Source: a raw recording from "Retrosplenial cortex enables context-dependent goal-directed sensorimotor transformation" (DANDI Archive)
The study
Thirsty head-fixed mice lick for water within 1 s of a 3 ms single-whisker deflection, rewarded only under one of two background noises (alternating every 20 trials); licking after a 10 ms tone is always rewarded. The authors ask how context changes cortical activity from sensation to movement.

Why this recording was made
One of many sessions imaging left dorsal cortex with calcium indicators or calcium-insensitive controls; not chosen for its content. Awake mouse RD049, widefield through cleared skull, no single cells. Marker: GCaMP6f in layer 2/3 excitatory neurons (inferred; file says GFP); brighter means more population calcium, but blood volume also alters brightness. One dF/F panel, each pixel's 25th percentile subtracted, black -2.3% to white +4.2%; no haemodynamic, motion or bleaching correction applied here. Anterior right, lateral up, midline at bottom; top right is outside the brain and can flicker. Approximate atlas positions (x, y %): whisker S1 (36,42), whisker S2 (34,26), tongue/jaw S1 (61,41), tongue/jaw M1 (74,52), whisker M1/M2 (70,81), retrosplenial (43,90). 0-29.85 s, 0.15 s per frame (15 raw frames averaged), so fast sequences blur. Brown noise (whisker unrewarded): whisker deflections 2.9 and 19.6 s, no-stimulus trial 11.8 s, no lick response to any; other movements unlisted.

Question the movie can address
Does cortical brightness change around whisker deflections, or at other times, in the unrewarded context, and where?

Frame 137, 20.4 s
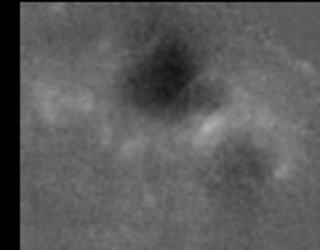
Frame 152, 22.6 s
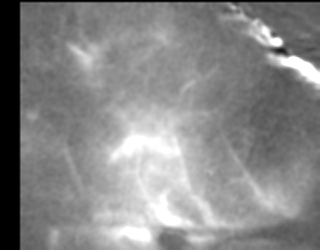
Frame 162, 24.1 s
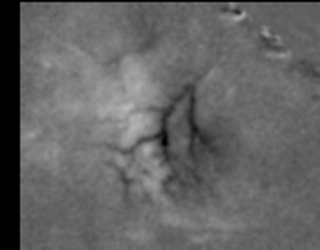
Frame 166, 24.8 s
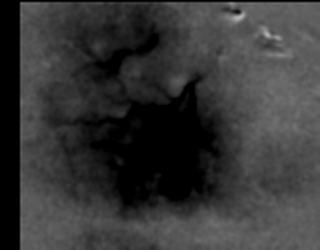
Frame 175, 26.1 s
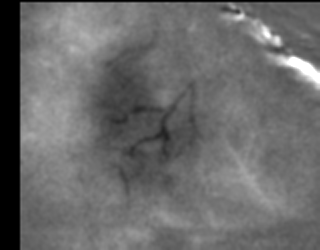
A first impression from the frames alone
Blood inflow appears to retrace the order of body-map activation, vessels first and tissue second. Seen: probable forelimb cortex is intensely bright at 22.9 s, and a band through whisker S1 and probable hindlimb/trunk cortex is bright at 23.9 s. Vessel branches near the forelimb site are dark at 24.1 s, forelimb tissue is black by 24.6 s while hindlimb/trunk tissue still glows between vessels, and by 24.8 s that tissue is dark too. By 26.1 s tissue is near baseline but the vessels remain dark. Established: functional hyperaemia lags firing by about a second, and haemoglobin absorbs excitation and emission light. Inference: the blood signal keeps the somatotopic order of one self-generated movement, in a single unaveraged event. Falling firing and the brain's return from displacement could exaggerate the match.

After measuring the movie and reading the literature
Blood darkening follows activity, but not its order
After a probable movement, the limb area of a mouse's cortex brightened and then darkened as blood arrived, surface vessels before tissue, but in this event the order of darkening did not copy the order of brightening, and similar bright-then-dark events occurred in a mouse with no calcium indicator.

The tests that would settle this, registered raw frames and a haemoglobin channel, could not be run. My test of whether darkening ignores local brightness came out mixed.

About three seconds after an unrewarded whisker deflection the brain edge flickers and limb cortex brightens, probably with an unlisted movement. Surface vessels then darken against bright tissue, tissue darkens, and vessels stay darker as tissue recovers. The edge is steady by then and the darkness follows branching vessels, so this looks like blood rather than displacement.

The first reader claimed blood retraced a forelimb-then-hindlimb order of activity. In this one event that order was absent. Probable hindlimb tissue stood at 3.8% at 22.65 s, forelimb at 3.15%, and both rose together within measurement limits. Hindlimb and whisker cortex brightened again until 23.85 s, which the still frames caught. Hindlimb tissue did darken up to 0.36 s later, but renewed calcium could hide arriving blood, and vessel contrast did not follow forelimb then hindlimb.

Across pixels, three of four timing measures gave about zero; bright centroid against zero crossing gave 0.40. It falls to -0.06 with an earlier bright window, which removes vessel darkening but also late activity.

Elsewhere, all five movies opened show bright-then-dark events, including two from one GFP mouse. Forelimb crossed zero before hindlimb in 11 of 13 events, clearly in 10; in 3 of 4 GFP events; and in 3 of 3 GCaMP events where hindlimb peaked first. So order of darkening need not follow order of peak brightness. Against a purely vascular order, brightness timing predicted darkening with positive sign in 13 of 13 events, an event's own map beat most others in 8 of 13, and the maps differ between events. GFP events show similar correlations, so these need not reflect calcium. Vessels led tissue in 13 of 13, often by under half a frame and with a biased mask.

Averaging to 0.15 s blurs the lags, clipping hides minima, per-pixel percentile subtraction moves zero levels, and excerpting gave the apparent order. Windows were chosen by hand and limb positions are inferred.

The passages retrieved from the source paper do not discuss this. Limb-cortex blood increase with movement (PMC6893036), blood-driven GFP signals (PMC12119086) and early venous haemoglobin loss (PMC11931294) are published.

Verdict: known haemodynamic contamination, vividly seen. Retracing of a body-map order is not supported; local coupling in general, and an arterial order, remain untested.

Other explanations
1. Local neurovascular coupling retraces the activation order (the reader's reading): about 12%. For: own-event correlations above (0.84 in the same-mouse 12 s event, 0.69 at 8.7 s, +0.40 here). Against: no FL-then-HL activation in this event; +0.40 vanishes with an earlier window; similar correlations in GFP. Coupling in general is not excluded; only this retracing is unsupported.
2. Masking alone: blood reaches FL and HL nearly together and persisting calcium delays HL. Part of my explanation; about 40% as the sole cause of the FL-HL lag here. For: HL and whisker S1 near 4% at 23.85 s; posterior HL vessel within 0.12 s of FL left limb. Against: 3 of 4 GFP events also darken FL first; lag grows at lower thresholds, after calcium should be fading.
3. Recurring arterial arrival order: about 8%. For: 12 of 13 anterior-first, 10 of 13 clear FL-first. Against: inconsistent maps, trunk not first by contrast half-time.
4. Brain movement: under 5% for the dark phase (steady edge, branching pattern), probably a large part of the 22.65 s flash.
5. Display clipping or percentile subtraction: hides minima and sets the zero level for each pixel separately, so zero-crossing maps could be shifted; the main-event lag holds at four thresholds.

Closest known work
Nearest: PMC6893036 (opened, passages): in awake mice locomotion raises blood volume and flow strongly in forelimb/hindlimb S1 but not in frontal cortex. Same: limb-cortex blood increase with movement. Differs: reflectance and averages, no FL-versus-HL order in the passages read.
PMC12119086 (opened, passages): GFP fluorescence in mouse dorsal cortex changes by amounts comparable to activity sensors, rises at locomotion onset, varies inversely with vessel cross-section and differs between regions; widefield included. Same: the contamination. Differs: no vessel-tree timing in the passages read.
PMC11931294 (opened, passages): early haemoglobin fall in draining and meningeal veins at locomotion, before the pial-artery-driven rise. Possibly related to bright vessels and midline at 22.65 s; movement is a rival.
PMC8270975 (opened, passages): vessel onset times vary between arbors with no resolved fixed order. Vessels-first here may only reflect stronger absorption in large vessels.
PMC7481125 (abstract opening only): retrograde pial dilation, awake mice.
Left as new: only the possible recurring anterior-first order, untested for cause.

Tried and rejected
Centroid vs -1% crossing, rho 0.80: circular, window ran into the fall. A shorter window still contains vessel darkening; one 0.45 s earlier removes the target-event correlation but also discards the late HL activity, so neither is a clean test. Own-versus-other-event prediction was run to show event-independence and did not: own map wins in 8 of 13. Vessel half-times at 8.7 s are unreliable (contrast changes 0.2-0.8%), and same-mouse vessel alignment is moderate (r 0.44). Direct motion estimation from dF/F was not possible; edge flicker was used. Haemoglobin-sensitive imaging, raw frames and body video were not available.

